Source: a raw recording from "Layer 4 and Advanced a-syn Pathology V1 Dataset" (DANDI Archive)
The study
Alpha-synuclein preformed fibrils, which seed Lewy-like aggregates, were injected into mouse primary visual cortex (V1), and neuronal calcium was imaged there in vivo months later. The collection covers layer 4 neurons at 3-6 months and an advanced stage at 11-13 months.

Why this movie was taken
It is one of many routine recordings, not chosen for what it shows. Live Thy1-jRGECO1a mouse 1163, 12 months after injection; the file does not say whether it received fibrils or was a control. Two-photon imaging of jRGECO1a, a red calcium indicator in excitatory neurons that brightens when they fire; it does not label aggregates. The run is labelled DG, read as drifting gratings; stimulus times are not stored. Left: fluorescence, fixed contrast. Right: same field, dF/F over each pixel's 30th percentile in this clip, black 0% to white +46%; fine speckle is noise, embossed edges are tissue motion. Excerpt of 600 from 1500 raw frames (10 per second), 4 averaged per frame, so 0.4 s apart, 0-59.6 s; rigidly aligned (shifts up to 7 px) and smoothed in time and space, so brief events are blurred. Bleaching uncorrected. Scale unknown; the view may be rotated or mirrored.

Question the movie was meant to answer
What calcium activity do excitatory neurons in this V1 field show during a visual stimulation run, where and when?

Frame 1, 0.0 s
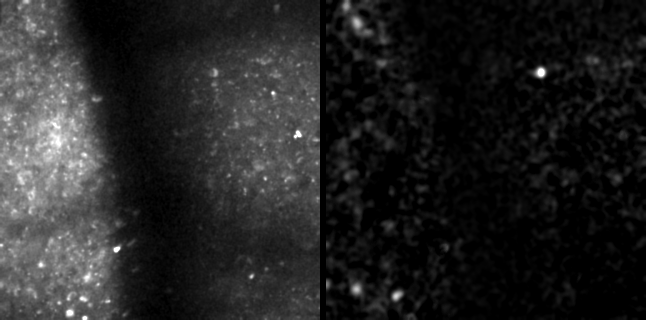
This is a patch of living primary visual cortex, where Thy1-driven excitatory neurons carry jRGECO1a. When a neuron spikes, voltage-gated channels admit calcium, the indicator binds it and brightens, then dims as pumps and buffers clear the ion. That decay is fast: half-times of 0.11-0.18 s were measured in anaesthetised Thy1-jRGECO1a mice (PMC6181368), so a source bright for a second or more is probably still firing. In healthy mouse V1, drifting gratings recruit sparse, orientation-tuned subsets of cells, while the surrounding mesh of axons and dendrites gives a more diffuse signal. Alpha-synuclein aggregates could disturb this, but this animal's treatment is unknown and aggregates are unlabelled.

Labelled tissue lies on both sides of a broad dark band, probably a large surface vessel whose blood absorbs light and shadows the tissue below; activity there is effectively hidden. Compact, very bright granules that stay dark in dF/F are not elevated now. They are probably indicator trapped in lysosomes, which is documented in these mouse lines (PMC6181368), or lipofuscin.

The network is mostly quiet, with sparse activity. One compact source in the dimmer tissue beyond the band is strongly above its baseline, matching a small bright structure, probably a soma or thick process. Two more are raised in the brighter tissue near the lower edge, and a weaker cluster near the upper corner. Whether a grating is showing cannot be known.

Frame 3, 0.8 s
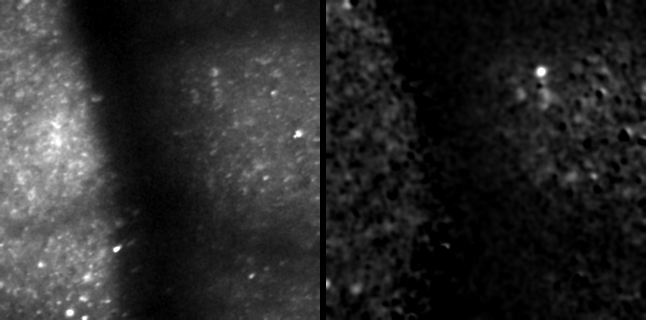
The brain probably shifts in this interval, as happens when a mouse moves or braces, so the apparent spread of activity needs caution. Many fine puncta soften or dim together at 0.8 s, leaving black, edge-shadowed holes in dF/F. Neurons do not lose calcium in that pattern; it fits displacement or a small focus change.

The compact source beyond the vessel stays strongly elevated throughout, suggesting continued firing or slow calcium clearance; its dF/F is at the display ceiling, so its time course is hidden. The two sources near the lower edge fade, one almost completely, and the upper-corner cluster weakens, consistent with calcium being cleared after earlier spikes.

New patches rise beside the persistent source and lower in the same tissue. Faint signals were already present at two of these sites at 0.4 s, so some neurons or processes may be joining in, but structures moving into focus could look the same. The faint tissue-wide lift is equally ambiguous.

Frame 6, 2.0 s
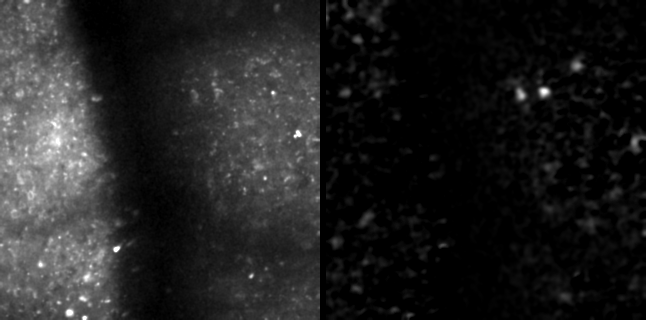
Activity passes from one small group of neurons or processes to their neighbours. The first compact source beyond the vessel dims from 0.8 s and is nearly at baseline by 2.0 s, so its calcium is being cleared once firing slows or stops. Two neighbours, only faint at 0.8 s, rise steeply by 1.2 s, stay bright at 1.6 s and then start to decline, one faster than the other. A fourth source nearby climbs more slowly and is still elevated at 2.0 s. This fast rise and slower fall fits spike-driven calcium entry. The staggered timing suggests separate cells, though local connections, different visual tuning or spontaneous firing could all produce it.

The fine puncta sharpen again by 1.6-2.0 s while the tissue-wide lift collapses, so that lift was probably largely displacement or defocus. The two neighbours stay bright after focus returns, making real activity the better reading of those earlier ambiguous patches. The curved signal beside the bright granules is probably motion.

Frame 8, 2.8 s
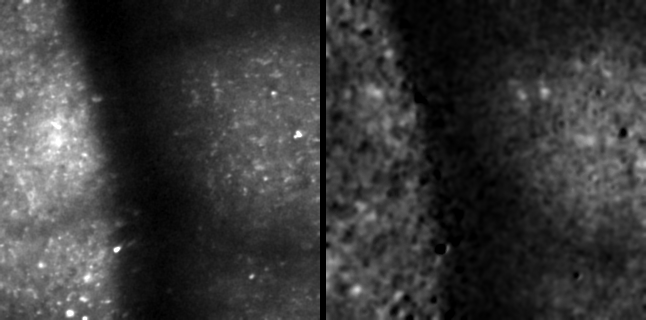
The small active group beyond the vessel is clearing its calcium while a diffuse signal rises in labelled tissue on both sides. Of the two neighbouring sources, the brighter falls gradually and the other is already faint by 2.8 s, as expected once firing slows. The fourth source holds at 2.4 s, then drops almost into the raised background, a speed within reach of this fast indicator.

The diffuse lift shows first beyond the vessel at 2.4 s and reaches about 12-14% on both sides by 2.8 s. Each region's average fluorescence rises, which sideways displacement alone would not produce, so the mesh of axons and dendrites is probably gaining calcium, perhaps with visual drive or arousal. In other work, V1 neuropil answers moving gratings more reliably than nearby cell bodies (PMC5519560). The dark holes at bright granules arise largely because granules do not brighten with the tissue around them, as expected of calcium-insensitive material. Fine puncta soften a little, so a small brain movement may add to the change. Broader patches now emerging on both sides, including one in the middle of the dimmer tissue, cannot yet be assigned to firing cells.

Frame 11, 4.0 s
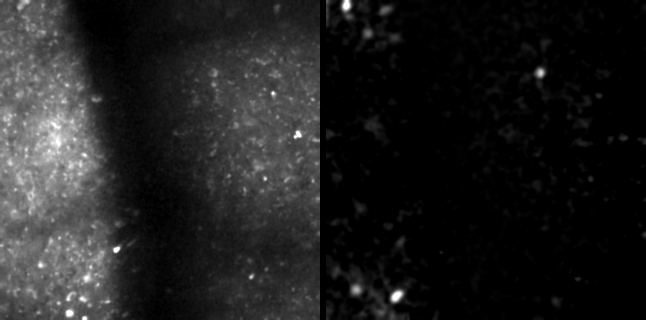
The diffuse calcium signal clears and leaves a few compact sources still active. The lift peaks around 3.2 s at about 15% on both sides of the vessel, halves by 3.6 s and is almost gone at 4.0 s. A fall this quick and complete is within jRGECO1a's clearance speed, and puncta are already sharp at the peak, so neuropil calcium is the better reading than displacement or defocus, although the tissue does shift slightly.

Beyond the vessel, the earlier pair fades and the first source, the one active at 0 s, rises again from 3.6 s to nearly 50% above its surroundings at 4.0 s. The same neuron or process is therefore probably firing a second bout. In the brighter tissue, two sources near the lower edge brighten by 3.2 s; one stays intense while the other starts to fade. The upper-corner group strengthens through 3.6-4.0 s. Both regions were active at 0 s, so the same cells may be firing again there too.

A row of spots near the granules and another above it peak at 3.2 s, then vanish with the lift; brief activity or motion could explain them.

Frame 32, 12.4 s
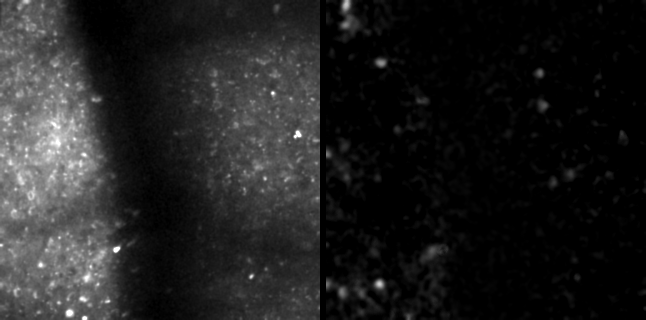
Activity keeps moving among small sets of neurons or processes, some sites are used repeatedly, and the diffuse lift begins to look regular. It peaks near 3.2, 6.8 and 11.2 s, roughly 4 s apart, on both sides and with fine puncta sharp, so neuropil calcium paced by some recurring input fits better than movement. A smaller lift at 5.2 s falls out of step.

By 8.4 s a source near the outer margin of the brighter tissue is strong, along with one of the lower-edge sources seen at 4.0 s. That lower source fades by 10.0-10.4 s and brightens again by 11.2 s, most simply another bout of firing. A compact source beside the vessel-edge granule peaks at 9.6 s, about 37% above its surroundings, and has largely faded by 10.8 s, as expected once calcium is cleared.

A weak lift at 8.8-9.6 s is almost confined to the tissue beyond the vessel; both sides rise only at 10.8-11.2 s, and this lift has collapsed by 12.0 s. One lower source rises about 30% above its surroundings and falls with it, as it did more weakly near 7.6 s, so a cell may be firing in step with the neuropil.

At 12.4 s a different lower source and a new upper one are active. Beyond the vessel, the first source is weakly raised again, with another beside it.

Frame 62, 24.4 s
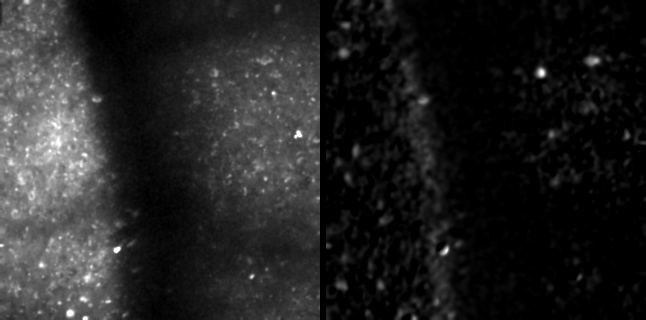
Activity again moves between small sets of neurons or processes, and some earlier sites are used again while the diffuse lift keeps its beat of roughly 4 s, with peaks near 15.2, 18.8 and 22.8 s. A lower source in the brighter tissue, active with the 11.2 s lift, brightens again near 16 s and from 19.2 to 20.8 s, then is nearly lost by 21.6 s as calcium is cleared. The upper site seen at 12.4 s is also active at 20.4-20.8 s, probably in a new bout. A third source, in mid-tissue, flickers near 20.4 s and rises again from 21.6 s, before the lift. Its neighbour joins by 22.8 s, about 27% above its surroundings, and both disappear with the lift by 24.0 s, so they are probably firing in step with it.

The lift starts weakly at 22.0 s, peaks on both sides around 22.8-23.2 s and collapses. Fine puncta stay sharp throughout, which favours calcium in the neuropil, with visual drive or arousal as candidate causes. At 24.0-24.4 s the raised strip along the vessel and the half-dark granule beside it indicate a small sideways displacement, not axonal activity.

Beyond the vessel, the first source fires in bouts near 16-18 s, 20.4-22.4 s and again strongly at 24.4 s, when a second source also brightens. Both are compact and outlast the lift, favouring real firing.

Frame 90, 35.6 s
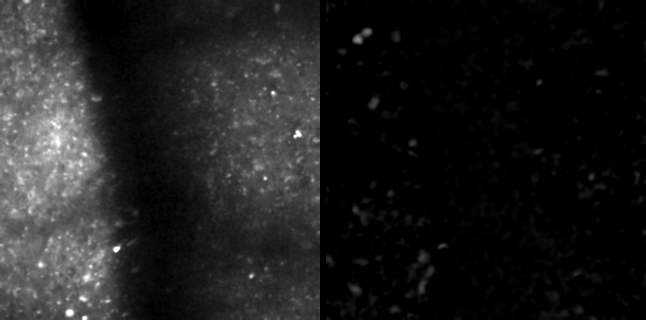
Activity shifts to new small groups of neurons or processes, passes through a large brain movement, then falls nearly quiet. Beyond the vessel, one of the neighbours that fired at 1.2-2.0 s has its strongest bout at 26.0-27.6 s, about 80% above its surroundings, overlapping a diffuse lift at 26.8 s. It is active again at 29.2 s and still raised at 31.6 s. In the brighter tissue the mid-tissue source from 22 s fires alone at 29.6-30.0 s.

The lift then comes in three waves. Those at 31.2 and 34.8 s keep the 4 s beat, as neuropil activity would. The wave between them, at 32.8 s and strongest beyond the vessel, is out of step and follows a sharp movement: puncta blur around 32.0-32.4 s and the brighter tissue's border draws back from the vessel. Displacement or defocus, perhaps with arousal, probably explains much of it. Two compact spots beyond the vessel that appear then and persist to 34.0 s are small bright granules coming into focus, so they are not good evidence of firing.

In the brighter tissue, a lower-edge source active near 4 s is strong again at 33.2-34.0 s and then dims, as does one in the upper corner. A source in upper mid-tissue rises at 34.4 s, peaks at 34.8 s and is largely cleared by 35.6 s, when an upper pair remains active.

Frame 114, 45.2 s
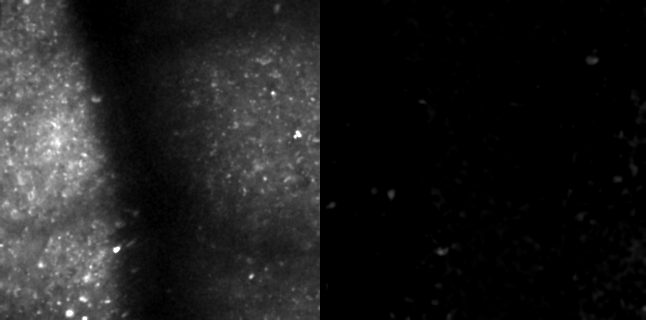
Diffuse lifts near 38.8 and 43 s each come with a small set of active neurons or processes, then activity falls to almost nothing. Beyond the vessel, a source seen at 24.4 s is raised at 37.2 s and again from 39.2 to 41.2 s, outlasting the first lift, and fades with another nearby source by 41.6 s.

In lower mid-tissue three close sites separate in time. One peaks at 42.0 s, about 32% above its surroundings, and is gone by 42.8 s. Of a tight pair just above it, one member is weakly raised from 41.2 s; the two are equally bright at 42.8 s, then the other, the mid-tissue source active at 30 s, grows stronger at 43.2 s and fades later. They are probably separate cells. An outer-margin source and several upper sites brighten at 42.8 s too.

This lift rises on both sides by 42.8 s to about 6% and collapses by 43.6 s. Puncta stay sharp and it arrives 4 s after the previous one, so neuropil calcium is the likely cause, perhaps from visual drive or arousal. One upper source and the later pair member outlast it, favouring real firing.

The outer-margin source dims by 44.0 s, rebrightens at 44.4-44.8 s, probably in a second bout, and fades by 45.2 s. Uncorrected bleaching could exaggerate this final quiet.

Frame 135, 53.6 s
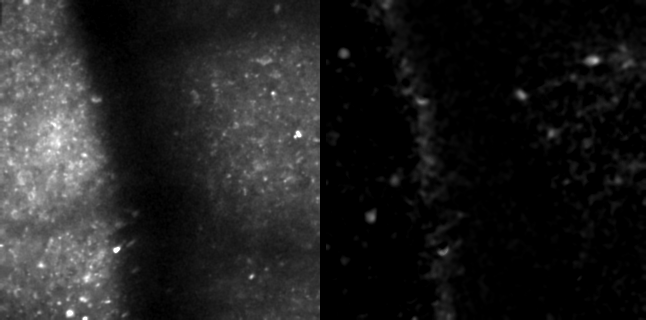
Small groups of neurons or processes fire in turn between two more diffuse lifts, near 46.8 and 50.8 s, which keep the 4 s spacing while puncta stay sharp. A mid-tissue source fires almost alone at 48.4-50.0 s, reaching about 39% above its surroundings near 49.2 s with the field otherwise quiet, so it is one of the clearest single events here. In the upper brighter tissue, one source emerges at 50.0 s, before the second lift, reaches the display ceiling by 51.2 s and is nearly cleared by 52.0 s. Its neighbour is weaker at 51.2 s but is raised alone at 53.6 s, so they are probably separate cells. Lower sources appear at 51.2 s but largely vanish with the lift, so their firing is less certain.

Beyond the vessel, two sources strengthen from 52.8-53.2 s. One is a neighbour that fired at 1.2-2.0 s and at 26-28 s; the other reuses a site weakly active at 45.2 s. Both rise after the lift has collapsed, favouring real calcium entry.

The raised strip along the vessel persists from 49.6 to 53.6 s through all these changes. The crescent at the nearby granule favours sustained tissue displacement over axonal activity, though vessel narrowing, exposing shadowed tissue, could contribute.

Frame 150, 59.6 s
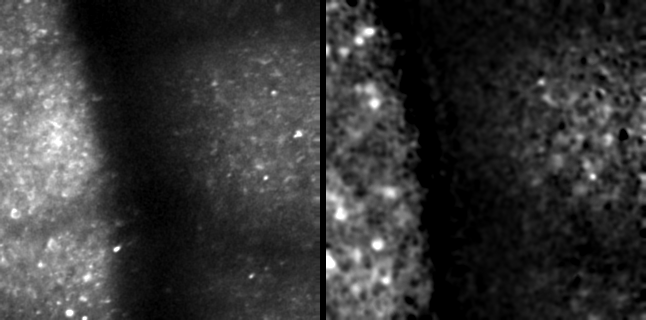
Two nearby neurons or processes in the brighter tissue fire in overlapping bouts, then many sites rise together in the largest diffuse lift of the clip. One of the two is already raised at 55.6-56.0 s, when a lift is fading. It leads at 56.8 s, its partner matches or overtakes it by 57.2-57.6 s, and both have dimmed sharply by 58.0 s as calcium is cleared. The partner was weakly active at 53.6 s, so this is probably a second bout. The tissue around them is nearly dark, making real firing the best reading.

The next lift begins by 58.4 s, peaks at 58.8-59.2 s, at about 26% in the brighter tissue and 20% beyond the vessel, and is partly down at 59.6 s. It falls on the 4 s beat of earlier lifts, but a brain shift comes with it: puncta blur at 58.4 s and the brighter tissue's border retreats from the vessel, as at 32 s. Neuropil calcium and movement are therefore probably mixed. Beyond the vessel, two of the brightest new spots are the granules that also brightened during the 32-34 s movement, so refocusing explains them better than firing. In the brighter tissue, several compact sources stay intense as the lift declines. One is the lower site active at 11.2 and 20 s; another matches a ring in the raw fluorescence, as expected for a soma with indicator excluded from its nucleus. Some recruitment is likely, perhaps with movement, arousal or visual drive, but the clip ends before the lift clears.

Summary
In this V1 field, Thy1-driven excitatory neurons admit calcium when they spike. jRGECO1a brightens, then dims as the ion is cleared. A probable surface vessel hides the tissue between two labelled regions.

Two kinds of activity overlap. Compact sources fire sparsely and keep changing membership. The first source beyond the vessel fires near 0, 4.4, 8-9.6, 12.6, 16-18, 20-22 and 25 s, then goes almost silent. A neighbour fires at 1.2-2.0, 26-28, 29 and 53.6 s. In the brighter tissue, a lower-edge source is reused near 4, 8.4 and 11.2 s, a lower source near 7.6, 11.2, 16 and 20 s, and a mid-tissue source near 22.8, 30, 37, 43 and 57 s.

The second kind is a diffuse lift on both sides of the vessel. It peaks at about 3.2, 6.8, 11.2, 15.2, 18.8, 22.8, 26.8, 31.2, 34.8, 38.8, 42.8, 46.8, 50.8, 55.6 and 58.8 s, usually by 5-15%. Most of these peaks occur with fine puncta sharp, and the bright granules do not rise, so neuropil calcium is the best explanation. Smaller lifts at 1.2, 5.2 and 32.8 s are out of step; those at 1.2 and 32.8 s come with blur and so with tissue movement. The largest and last lift, at 58.8 s, mixes the beat with movement.

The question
Largely answered for where and when. Small sets of compact sources, probably somata or thick processes, fire on both sides of the vessel, often for one to a few seconds and sometimes again, over a neuropil signal that recurs every 4 s. The clearest single-source evidence comes from quiet-background periods: 0 s, 1.2-2.0 s, 12.4 s, 24.4 s, 49.2 s, 53.6 s and 56.8-57.6 s. Two compact spots beyond the vessel at 32-34 s and 58.4-59.6 s are refocused granules, not firing.

The beat is probably set by the stimulus, but without stimulus times this stays an inference. The movie cannot show tuning or assign any one bout to a grating. With unknown treatment and unlabelled aggregates, it says nothing about alpha-synuclein effects. Activity below the vessel is hidden.

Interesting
1. The 4.0 s beat is not private to this animal. Five of six recordings compared, from three mice, have their main rhythm at 3.97-4.03 s. In four recordings, from three mice (1163, 1166 and 1181), the lifts also fall within about 0.4 s of the same moment in the cycle when time is counted from the start of each recording. Frame-to-frame movement shows no comparable beat in this recording, and the rhythm remains when blurred frames are left out. A grating sequence on a fixed clock explains this better than spontaneous rhythm or movement. It agrees with other work in which V1 neuropil follows gratings more reliably than nearby cell bodies (PMC5519560). The stimulus log would settle it, and would show whether lift size varies with orientation.

2. Cells relate to the beat in different ways. The lower source in the brighter tissue brightens with or just after several lifts (7.6, 11.2, 16 and 19-21 s, and again at 59 s), while the first source beyond the vessel fires mostly between lifts. They might prefer different stimulus phases or orientations, or the second might be largely spontaneous. This is tentative, resting on few events. Aligning all sources to stimulus and motion traces over the full 1500 frames would test it.

3. Very bright granules do not follow the lifts: measured against their surroundings they change by only about -2 to -5%, while the tissue around them gains 9-14%. That also explains many dark granule holes in dF/F. Indicator trapped in lysosomes is likely, as reported for Thy1-jRGECO1a lines (PMC6181368) and shown with LAMP-1 in virally labelled V1 (PMC4846379); lipofuscin is also common in ageing mouse cortex (PMC10067636). They need not signal disease. Emission spectra, unlabelled age-matched mice, and LAMP1 and phospho-synuclein staining could separate these.

